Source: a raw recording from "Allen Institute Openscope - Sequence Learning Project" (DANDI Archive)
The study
Head-fixed mice on a running wheel passively watch three 2 s greyscale natural movie clips (A, B, C) while multi-plane two-photon microscopy images four visual cortical areas at two depths each. Random-order sessions come before and after training on the fixed sequence A-B-C.

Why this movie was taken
It is one of many routine recordings, not chosen for what it shows, and may be uneventful. Awake male mouse 686381 (123 days; Cux2-CreERT2;Camk2a-tTA;Ai93), one earlier training session on record; anteromedial visual cortex (AM), 269 µm deep, 27 min into the session, repeats 274-284 of 500. GCaMP6f in upper-layer excitatory neurons brightens when a cell fires. Left: fluorescence, fixed contrast. Right: same field as dF/F against each pixel's median in this clip, black 0% to white +36%; only increases show, and flickering speckle is noise. 142 frames, 0-59.32 s, about 0.42 s apart, each averaging 4 raw frames, so fast events blur; 1.2 µm pixels. Motion-corrected by the authors, cropped, shrunk and smoothed. Clips run back to back: A starts at 0.8 s and every 6 s after, B 2 s after A, C 4 s after A. Wheel speed is about 0 until 42 s, then averages 8-28 cm/s per 3 s bin.

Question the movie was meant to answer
Do cortical neurons come to predict a learned sequence, and does fluorescence here change with the clips or running?

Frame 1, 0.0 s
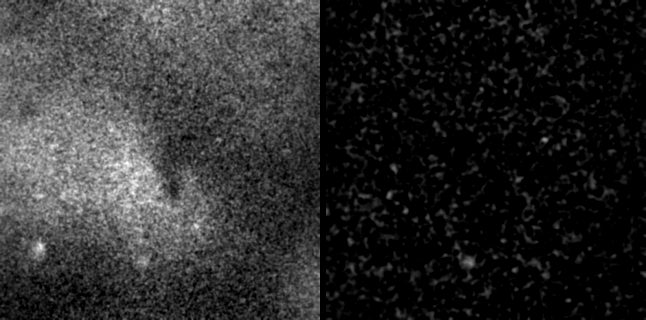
This tissue is the superficial cortex of AM, a higher visual area that receives input from primary visual cortex and sends signals on to other cortical areas. Its excitatory pyramidal neurons carry GCaMP6f: when a cell spikes, calcium enters through voltage-gated channels, binds the sensor and raises its fluorescence, which then decays over several hundred milliseconds. The diffuse glow between cell bodies probably comes from labelled dendrites and axons, in and out of focus. The dark wedge cutting into it is probably a blood vessel, or the shadow of one lying above, since vessels lack the sensor and blood absorbs light.

The experiment asks whether repeating A-B-C makes these neurons respond in anticipation of the next clip, and whether running changes their activity. The expected direction is not obvious: running raises average activity in mouse V1, but in AM activity often falls with running speed, while single-neuron responses become more reliable [PMC8967903].

At this moment clip C is ending and the mouse is still. The population is mostly quiet: dF/F is near the noise almost everywhere. One soma-sized spot below the vessel tip stands modestly above its own median, so that neuron has probably fired recently, though one frame cannot tie this to clip C. The brightest cell body, near the lower edge of the glow, shows no clear dF/F increase, so its brightness is close to its usual level, perhaps from strong expression or sustained calcium.

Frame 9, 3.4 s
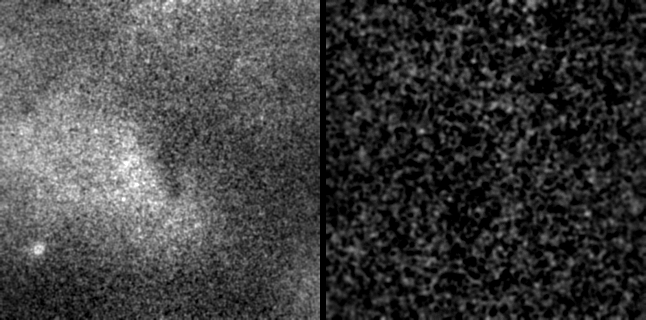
The field over AM brightens as a whole about half a second into clip B, after staying at or below baseline through clip A. Fluorescence is still near its median at 2.9 s, just after B begins, then clearly up almost everywhere at 3.4 s, with no cell body standing out. Many labelled dendrites and axons becoming active at once could do this, with out-of-focus fluorescence blending their signals, but the pattern argues against it. The brightest tissue gains about as much fluorescence as the dimmest, although its baseline reading is over 40% higher, and the dark vessel wedge brightens too. Calcium in labelled processes should add most where there is most sensor, whereas screen light leaking into the detector would add an even layer. Leaked light that follows B's scenes is therefore the likelier source, with a small neural share possible. Running cannot explain it, since the wheel is still, and one B presentation cannot show prediction.

The neuron below the vessel tip is back at background by 0.4 s. That fits the end of a brief GCaMP6f transient, but such a fast loss makes firing less certain than I suggested. The brightest cell stays visible throughout, without a clear transient.

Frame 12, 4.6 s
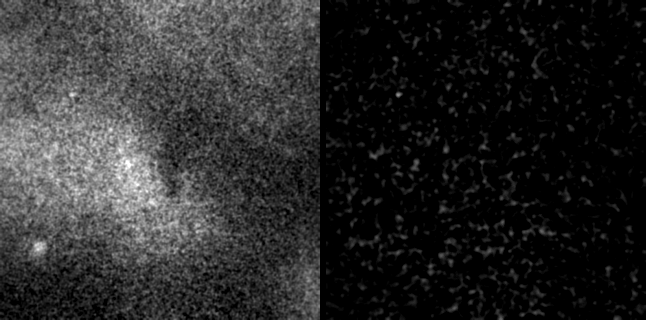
The field-wide brightening over AM ends before clip B does. The diffuse signal stays raised through 3.8 s, eases by 4.2 s, then falls below its median across the field by 4.6 s, with B still playing until 4.8 s. So it does not simply follow the clip's presence; it follows something in B's scenes, or swings on its own. GCaMP6f can decay this quickly once firing stops, so the speed alone allows a neural origin.

The evenness of the fall does not favour one. Dim and bright tissue lose nearly the same amount of fluorescence, and the vessel wedge darkens along with the tissue, as it would if leaked monitor light dimmed with the scene. The next B, at 8.8 s, will test whether the timing repeats.

A small spot at the upper edge of the glow brightens at 4.6 s, possibly a small soma or dendrite, but a single frame cannot establish firing. The brightest cell shows no clear transient.

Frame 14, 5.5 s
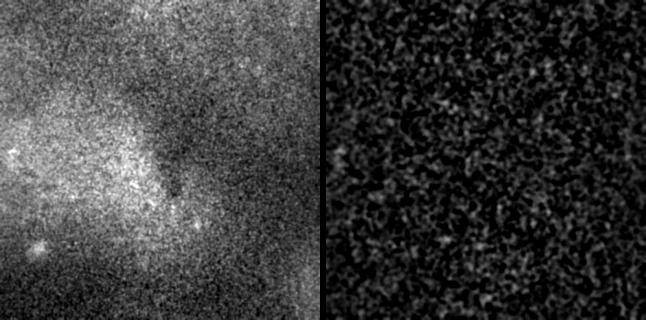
The field over AM brightens again as clip C replaces B at 4.8 s. From below its median at 4.6 s the diffuse signal climbs well above it by 5.0 s and holds there at 5.5 s, nearly as high as early in B. A second rise that starts with a clip change could be a visual response of labelled dendrites and axons, but it is spread over vessel shadow and tissue alike, so brighter scenes at the start of C leaking into the detector fit at least as well. The brightest tissue gains slightly more than the dimmest, which leaves room for a small neural share.

A soma-sized spot at the outer left edge of the glow is brighter than its surroundings at both 5.0 and 5.5 s. Its persistence above the general rise makes a local calcium increase likely, starting within about the first half second of C, whereas the upper-edge spot is gone by 5.0 s and may have been noise. The brightest cell still shows no clear transient.

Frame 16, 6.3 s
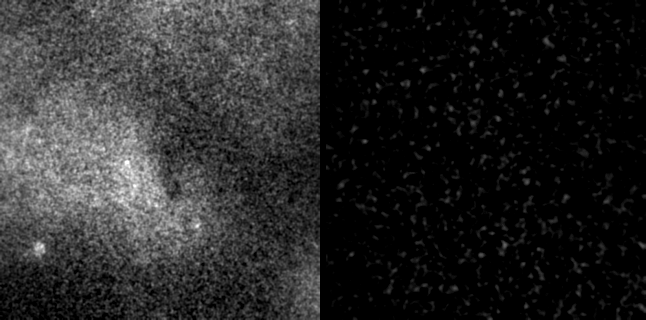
The diffuse signal over AM sinks again in the second half of clip C. It is back at about its median by 5.9 s, 1.1 s into C, and clearly below it by 6.3 s. GCaMP6f losing calcium after many dendrites and axons fall quiet could look like this, and the brightest tissue does lose somewhat more than the dimmest. But most of the loss is shared by dim tissue and the vessel wedge, so dimmer scenes late in C, reaching the detector as stray light, remain the simpler cause. The signal also dropped late in B, so each clip so far begins brighter than it ends. The wheel is still, so running is not the cause.

The spot at the left edge has lost its dF/F increase by 5.9 s. If it was a calcium rise, it was brief, about a second, as after a short burst. The brightest cell keeps its usual size and brightness at 5.9 and 6.3 s, which gives no sign of a focus shift. No other neuron shows a clear transient.

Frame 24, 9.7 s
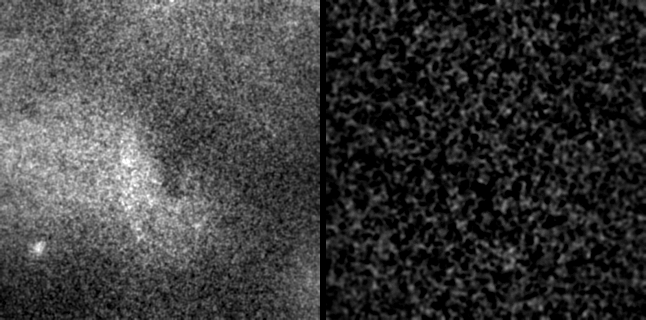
The diffuse signal over AM rises early in clip B again, passing the test set earlier. It is low at 8.4 s, just before B starts at 8.8 s, clearly raised across the field at 9.3 s and still high at 9.7 s, close to the first B's timing. This favours something locked to the clip over a spontaneous swing. The gain is again about equal over dim and bright tissue, as expected if stray screen light follows B's scenes; driven dendrites and axons should add more where labelling is dense. The low level at 8.4 s gives no sign of anticipation. The mouse is still, so running is not involved.

During clip A the signal stays a little low at 7.6 s, then rises slightly across the field at 8.0 s and collapses by 8.4 s. That quick reversal is too small to assign to light or to firing. The candidate neuron from 0.0 s shows no rise at 8.0 s, and no other cell keeps a signal for more than one frame.

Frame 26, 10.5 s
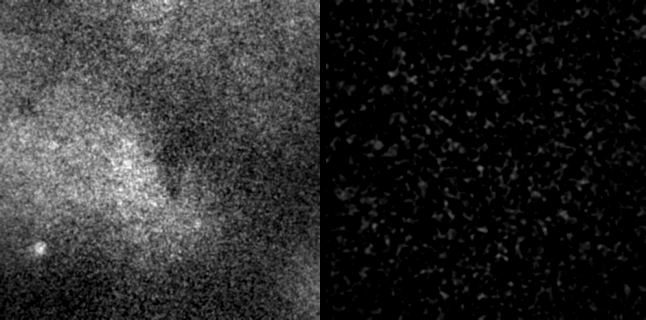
The diffuse signal over AM falls late in clip B for the second time. It stays raised at 10.1 s, about 1.3 s into B, then drops below its median across the field by 10.5 s, with B still playing. The first B showed nearly the same course, raised until about 1.4 s and low by 1.8 s, so both the rise and the fall now appear tied to B's content. A slow spontaneous swing that matched twice by chance is less likely, though two repeats are few.

The fall removes almost exactly the same amount of fluorescence from the dimmest and the brightest tissue, and the vessel wedge darkens too. If labelled dendrites and axons were falling quiet, the densely labelled glow should lose most, so monitor light that follows B's scenes now explains the change better than calcium does. No individual neuron shows a clear transient, including the brightest cell, so neither a selective cellular response nor prediction is visible. The mouse is still, so running plays no part.

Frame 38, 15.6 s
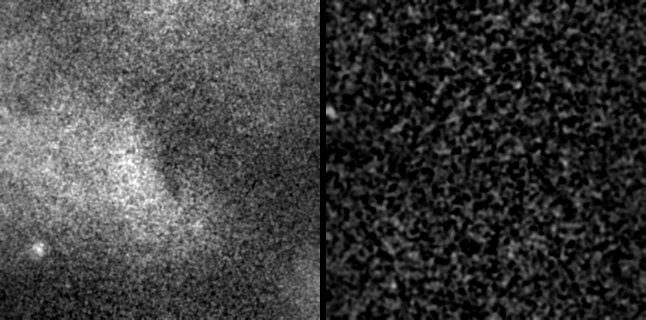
A neuron at the left edge of the glow fires strongly in clip C, giving this movie's first convincing single-cell response. Its soma-sized spot is quiet at 10.5 s, only faint at 10.9 s as C begins, exceeds the +36% dF/F limit at 11.4 s (0.6 s into C), then fades over the next second and is at background by 13.0 s. A burst of spikes probably loaded the sensor with calcium, which then cleared at about GCaMP6f's pace. Neither leaked light nor a field-wide focus shift would brighten only one cell. The weaker spot at 5.0-5.5 s, also early in C, was at the same place, which suggests that this neuron prefers C; the next C, at 16.8 s, can test that.

Other cells follow. An elongated soma or process beside the vessel tip brightens at 11.8 s and again at 13.0 s, and at 13.0 s, just into A, a separate spot lights up about 17 µm from the C neuron.

The diffuse signal is very low at 14.7 s, just before B, and raised by 15.6 s. This third rise strengthens clip locking but not its neural origin, and again shows no anticipation. A spot at the left border at 15.6 s is apart from these cells and unidentified. The mouse is still.

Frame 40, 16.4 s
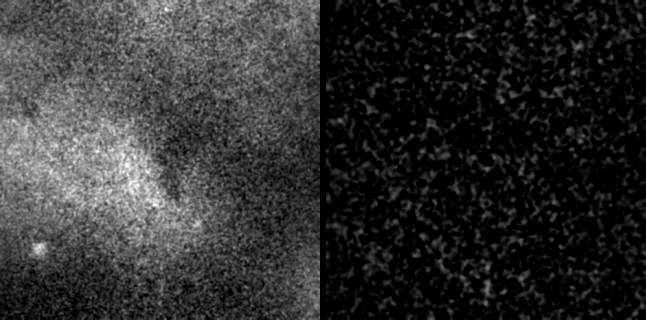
The diffuse signal over AM drops late in clip B for the third time. It is raised at 15.6 s, a little lower at 16.0 s and back to about its median by 16.4 s, 1.6 s into B. The earlier two falls came at nearly the same point, so a coincidental spontaneous swing is now unlikely.

If the signal were neural, many labelled dendrites and axons would be reducing their firing together after B's early scenes, and GCaMP6f would then lose calcium. However, cortical responses usually vary between repeats and between cells, whereas this signal is regular, and the last step down takes the same amount of fluorescence from dim tissue, bright tissue and the vessel wedge. Screen light reaching the detector is therefore the more plausible source.

The left-border spot has essentially gone by 16.0 s, too brief to establish firing. Faint elongated spots low in the glow at 16.0 s, and slightly deeper into the dark border at 16.4 s, could be processes but barely exceed noise. The brightest cell shows no transient, and the mouse is still.

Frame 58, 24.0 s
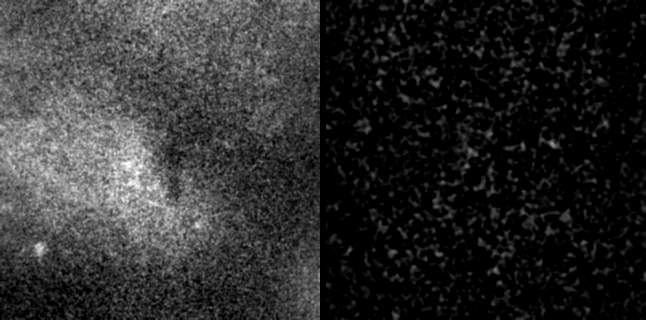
The neuron at the left edge of AM's glow fires again in clip C, as a preference for C predicts. Its soma brightens at 17.2 s, 0.4 s into C, at the same place as before, is fading at 17.7 s and is gone by 18.1 s, about as fast as GCaMP6f clears calcium after a short burst. A second, smaller elongated spot deeper in the glow brightens and fades with it, probably a co-active cell or process. Neither responds in the next C, from 22.8 to 24.0 s, so the C response is selective but not reliable.

The diffuse signal is high at 21.5 s, early in B, and low by 22.7 s, late in B, a fourth matching cycle. It also jumps at 18.9 s, within a fraction of a second of A's start, by the same amount over dim and bright tissue. So early a change leaves little time for a visual response and the sensor's rise, although each frame averages about 0.4 s, so it is the evenness that points more firmly to screen light. A local patch in the lower right corner at 22.7 s has faded by 24.0 s and stays unidentified. The mouse is still.

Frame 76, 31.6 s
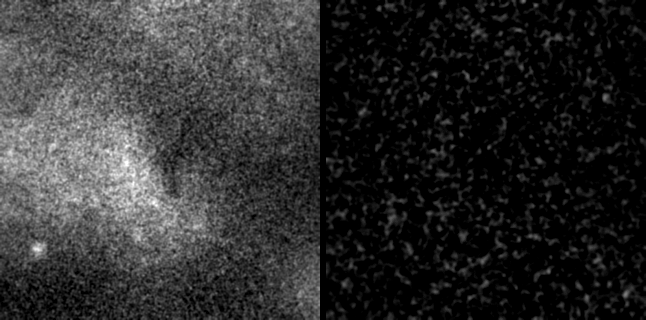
A cell in the upper field, beyond the vessel, flashes once while the rest of AM stays nearly silent. At 29.9 s, 1.1 s into clip C, a compact soma-sized spot rises to about 40% dF/F while its surroundings dim, and it is gone 0.4 s later. A short burst is the likely cause, though one frame cannot tie it to C. The C-responsive neuron at the left edge brightens only weakly at 29.0-29.5 s, again early in C, so it probably fired few spikes this time.

The diffuse signal completes a fifth matching cycle. It is near median early in A at 25.2 s, very low late in A at 26.5 s, high 1.0 s into B at 27.8 s, low again late in B at 28.6 s, recovers as C begins at 29.0 s and sinks by 30.3 s. The low just before B again gives no hint of anticipation.

The rise in B is as large, in absolute fluorescence, over the vessel shadow and dim lower tissue as over the bright glow. A calcium rise in labelled dendrites and axons should favour labelled tissue, whereas screen light adds an even layer. This tips the balance clearly toward leaked light. The mouse is still.

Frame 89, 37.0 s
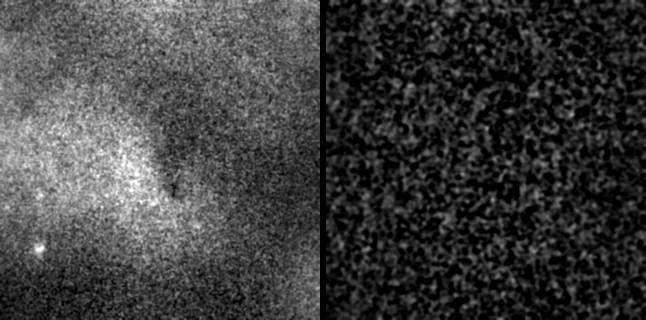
A neuron low at the left edge of AM's glow probably fires late in clip B. Its compact spot stands out at 34.5 s, 0.3 s before C, while the tissue around it is dim, so leaked light cannot explain it. By 35.3 s, 0.5 s into C, it is gone, as GCaMP6f allows after a short burst. It is not the C-responsive neuron, which lies almost 50 µm away and shows no clear transient in this C, so that cell's preference for C stands while its reliability falls further. Firing before C could be anticipation, but a response to B's last scenes or spontaneous activity is just as likely from one event. A third cell, at the lower left of the glow, brightens modestly at 36.6 s, at the end of C.

The diffuse signal repeats a sixth time: low late in A (32.4 s), high 0.4 s into B (33.2 s), low late in B (34.5 s). It is also high at 37.0 s, within about half a second of A's start, as at 18.9 s, which again fits screen light. A faint spot below the vessel tip at 36.2 s, late in C, barely exceeds speckle. The brightest cell shows no transient, and the mouse is still.

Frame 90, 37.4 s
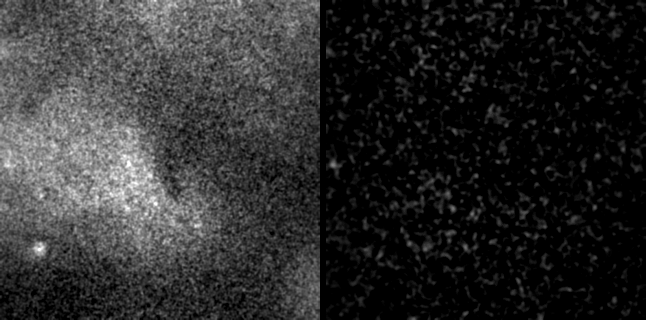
The diffuse signal in AM drops from raised to below its median within one 0.42 s step, reaching the low by 0.6 s into clip A. GCaMP6f could lose much of its signal that fast if many dendrites and axons stopped firing together, but the pattern of the loss argues against this. The labelled glow keeps more positive dF/F than the vessel shadow and the dim tissue around it, and the glow stands out more sharply in the fluorescence. Removing a roughly even layer of screen light would do this, because it takes the largest fraction where baseline is dim, whereas falling calcium should mainly dim labelled tissue.

A small spot at the left border of the glow is slightly brighter at 37.4 s while its surroundings dim, so a neuron or process there may be starting to fire; one weak frame cannot establish it. The brightest cell shows no transient, and the mouse is still, so running plays no part.

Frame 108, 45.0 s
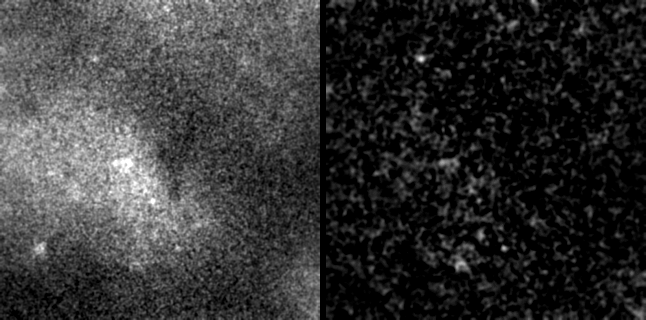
Individual neurons in AM become strongly active around the start of running. One soma at the lower left of the glow begins to brighten at 41.7 s, 0.9 s into clip C and while the wheel still averages zero, exceeds +36% dF/F at 42.5 s and fades by 43.8 s, so its burst may precede running. The left-edge C neuron also brightens weakly at 41.2-41.7 s.

Then, in the first clip A of the running period, a group fires in close order. At 43.8 s, 1.0 s into A, a soma at the left border passes the display limit, two cells side by side at the right border and one above the glow brighten, and a neuron in the left glow starts to rise. That last cell peaks above +36% at 44.2 s, 1.4 s into A, as the others fade. The right-border pair is probably two cells: nothing else in the field is doubled and the frame has not shifted. None of these cells stood out in A while the mouse was still. By 45.0 s other, weaker spots appear near the vessel and below the glow.

Running or arousal may let these cells respond to A's scenes. The field stays in register to within a pixel, so movement is an unlikely source, but one onset cannot separate state from chance. The diffuse signal completes a seventh cycle, low at 38.7 s and high at 40.0 s, before running began.

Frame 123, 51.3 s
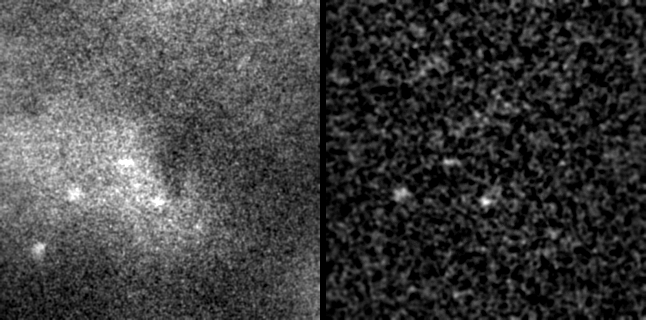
A set of AM neurons fires again in clip A, one cycle after doing so at the start of running. At 49.6 s, 0.8 s into A, the left-border soma again passes +36% dF/F, one of the right-border pair brightens, and the neuron in the left glow begins to rise; it exceeds the limit at 50.1 s. These are the same cells as at 43.8-44.2 s, in the same order and at nearly the same point in A, so they are probably responding to particular scenes. They were silent in A while the mouse was still, so running or arousal may gate the response. A larger neuron joins them this time, above +36% by 50.1 s and brightest at 50.5 s, and is still fading at 51.3 s. A faint streak from it may be its dendrite.

Because these bursts begin about 1 s before B, and the order of firing follows A, they look more like responses to A than anticipation of B.

Other cells had fired in the preceding clip C: one in the left glow from 47.1 to 48.4 s and two in the upper right, in turn, at 47.5-48.4 s. The C neuron at the left edge did not join. Running does not keep the population active, since 46.3 s is nearly silent. At 51.3 s, 0.5 s into B, a spot by the vessel tip brightens, and a weaker elongated one along the vessel edge, also raised at 45.0 s, returns. The diffuse cycle persists.

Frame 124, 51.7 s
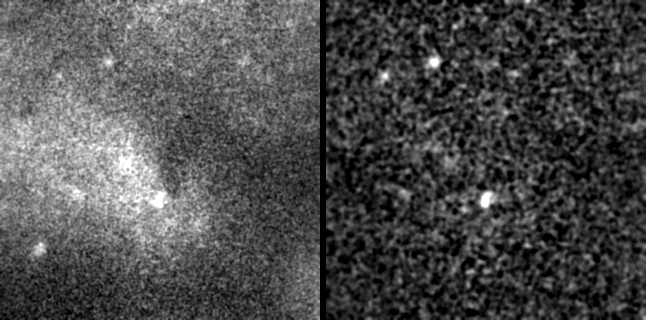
A neuron beside the vessel tip goes on firing into clip B as others join it. Its signal, already up at 51.3 s, now exceeds +36% dF/F at 0.9 s into B. GCaMP6f rises within about 0.1 s of a spike, so continued growth over a 0.42 s step suggests more spikes rather than one early burst. Its longer outline could include a proximal dendrite. Two compact cells or processes above the glow also brighten, one past the limit and one less so.

The diffuse signal reaches its highest level so far, about twice its usual peak in B. Unlike the earlier even cycle, the extra part is nearly three times larger over the brightest labelled tissue than over the dimmest. Screen light cannot do that, so dendrites and axons in the glow are probably active together, the first good sign of a shared calcium rise in this neuropil. It comes during running, and a brief aroused state or B's scenes could drive it.

Meanwhile the larger late-A neuron fades to a faint streak, consistent with calcium clearing. Different cells are thus active in turn. No earlier B showed this group so clearly, so a fixed B response is not established.

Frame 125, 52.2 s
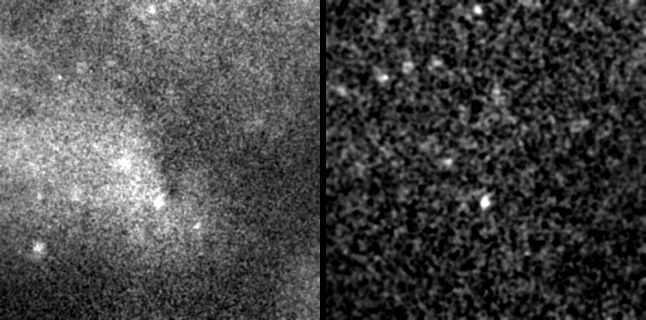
The neuron beside the vessel tip keeps its calcium high 1.4 s into clip B, still above +36% dF/F after at least 0.4 s there. GCaMP6f would usually have lost much of a single burst's signal by now, so continued spiking is likely, though the display limit hides the true peak and a large burst could still be decaying. Its outline is more compact, so the earlier elongation may have been a dendritic signal that has since faded.

Above the glow, activity passes between cells. The stronger transient has mostly decayed, the weaker one persists, and a third soma-sized spot appears between them. Another cell or process near the upper border brightens sharply, with fainter rises at the left border and inside the glow. Different neurons may be driven by successive scenes in B, with running or arousal raising their excitability.

The diffuse signal eases over the field as a whole, as it does at this point in every B, but its excess over earlier Bs remains and is still about three times larger over the brightest labelled tissue than over the dimmest. Screen light is thus probably falling while dendrites and axons in the glow stay active along with the cells.

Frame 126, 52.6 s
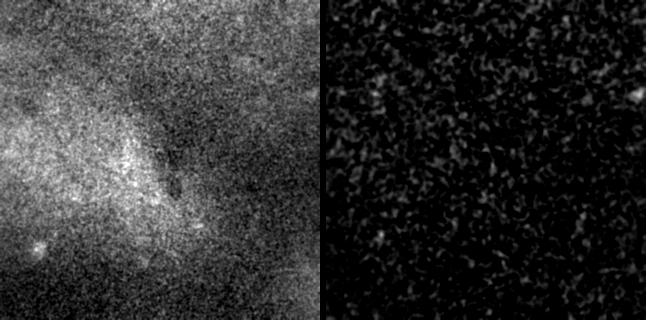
The active neurons in AM lose their signal nearly together late in clip B, 0.2 s before C. The cell beside the vessel tip falls from above +36% dF/F to near background in one 0.42 s step, the cells above the glow and near the upper border fade with it, and the extra diffuse signal in the labelled glow shrinks too. A shared end of firing could explain this: if cells and neuropil were driven by one input or one brief state, they would stop together, and GCaMP6f clears calcium quickly. The drop in screen light late in B lowers every cell's dF/F a little further.

Movement during running is a weaker explanation. The field is in register with the rest of the movie and the brightest cell keeps its ordinary size, so nothing shows that the cells slid sideways or left focus, although a very small axial shift cannot be ruled out.

One spot at the right border brightens modestly, near but apart from the earlier pair, and is probably another cell. No cells are collectively active just before C.

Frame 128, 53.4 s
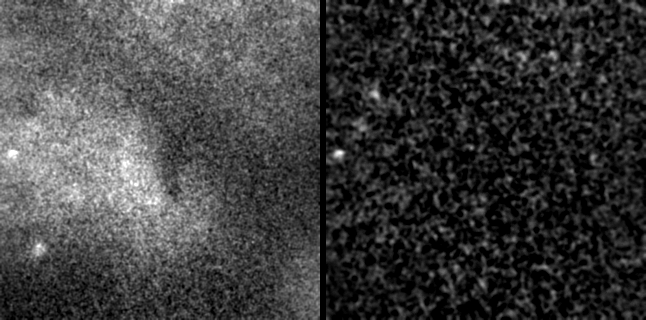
The C-responsive neuron at the left edge of AM's glow fires as clip C begins. Its soma is not distinct at 52.6 s, is up at 53.0 s (0.2 s into C) and near or above +36% dF/F at 53.4 s (0.6 s into C). The growth over two frames suggests continued spiking or a burst starting near the first sample. It lies within about 2 µm of the spot seen early in C at 11.4 and 17.2 s, so this is the same cell, firing at the same point of the clip, now in a running mouse. As before, nothing clear precedes C's onset, and each frame averages about 0.4 s, so a quick response to C's first scenes fits better than anticipation.

A fainter soma or process in the upper glow, weakly raised at 52.6 s, stays up through 53.4 s. The right-border spot also lasts to 53.0 s, then fades, which makes a calcium transient likely there.

The diffuse signal rises above its median at C onset, as at 5.0 s, consistent mainly with screen light. That widespread change cannot explain the local rises.

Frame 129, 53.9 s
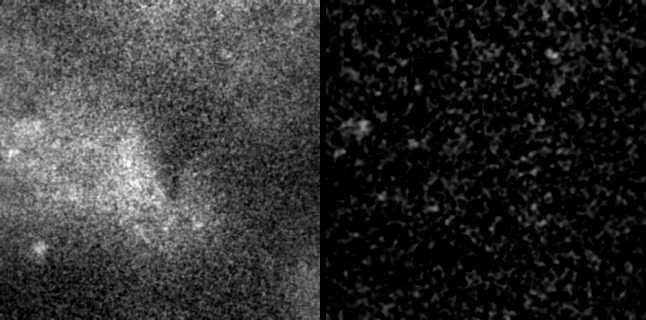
The left-edge neuron of AM stops firing, or nearly so, and its calcium clears. Its soma was near or above +36% dF/F at 53.4 s and keeps only a faint remnant at 53.9 s, 1.1 s into clip C. This suggests a short burst early in C rather than sustained firing. A fall this steep in one step is plausible for GCaMP6f, though lower screen light could exaggerate it.

The soma or process in the upper glow also fades, while a patch between it and the left-edge neuron, weak at 53.4 s, becomes brighter and broader. Because the tissue around it dims, added light cannot explain this; a blurred soma with dendrites, or two adjacent cells, may be active. A small spot beyond the vessel, in the upper field, also grows clearer and may be another weak response.

The diffuse signal falls back to about its median, as it did 1.1 s into C at 5.9 s, so the screen-light pattern persists during running.

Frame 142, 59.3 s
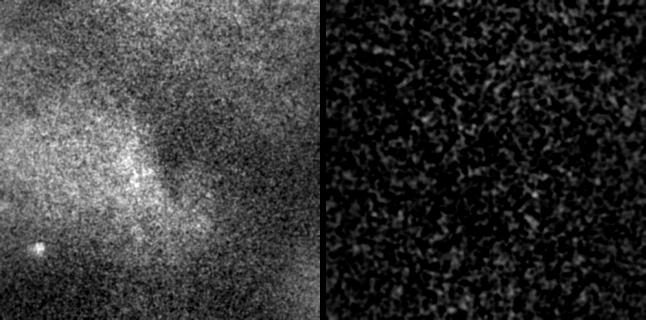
The same AM neurons fire in clip A for a third time in a row. After an upper-left cell bursts at 54.3 s and the weak spot beyond the vessel strengthens, late in C, one right-border cell rises at 54.7 s, near the switch to A, and stays bright to 56.0 s. At 55.5 s, 0.7 s into A, its partner and the left-border soma light up, and at 56.0-56.4 s the neuron in the left glow exceeds +36% dF/F. These cells sit exactly where cells fired at 43.8-44.2 s and 49.6-50.5 s, in nearly the same order, so they respond reliably to A's scenes. None did so in the seven As while the mouse was still, so running, or the arousal that comes with it, probably gates them. The right-border cell's start near the switch could hint at anticipation, but that frame averages about 0.4 s and the cell did not start early before.

The larger late-A neuron of 50.5 s stays silent, and no strong transient shows during B at 57.2-58.5 s, so neither B nor running alone explains the earlier B group. The left-edge C neuron is also silent 0.5 s into C, so its response is selective but unreliable. The diffuse cycle repeats. Firing here is sparse but in part clearly locked to the clips, and this gives no clear evidence of prediction.

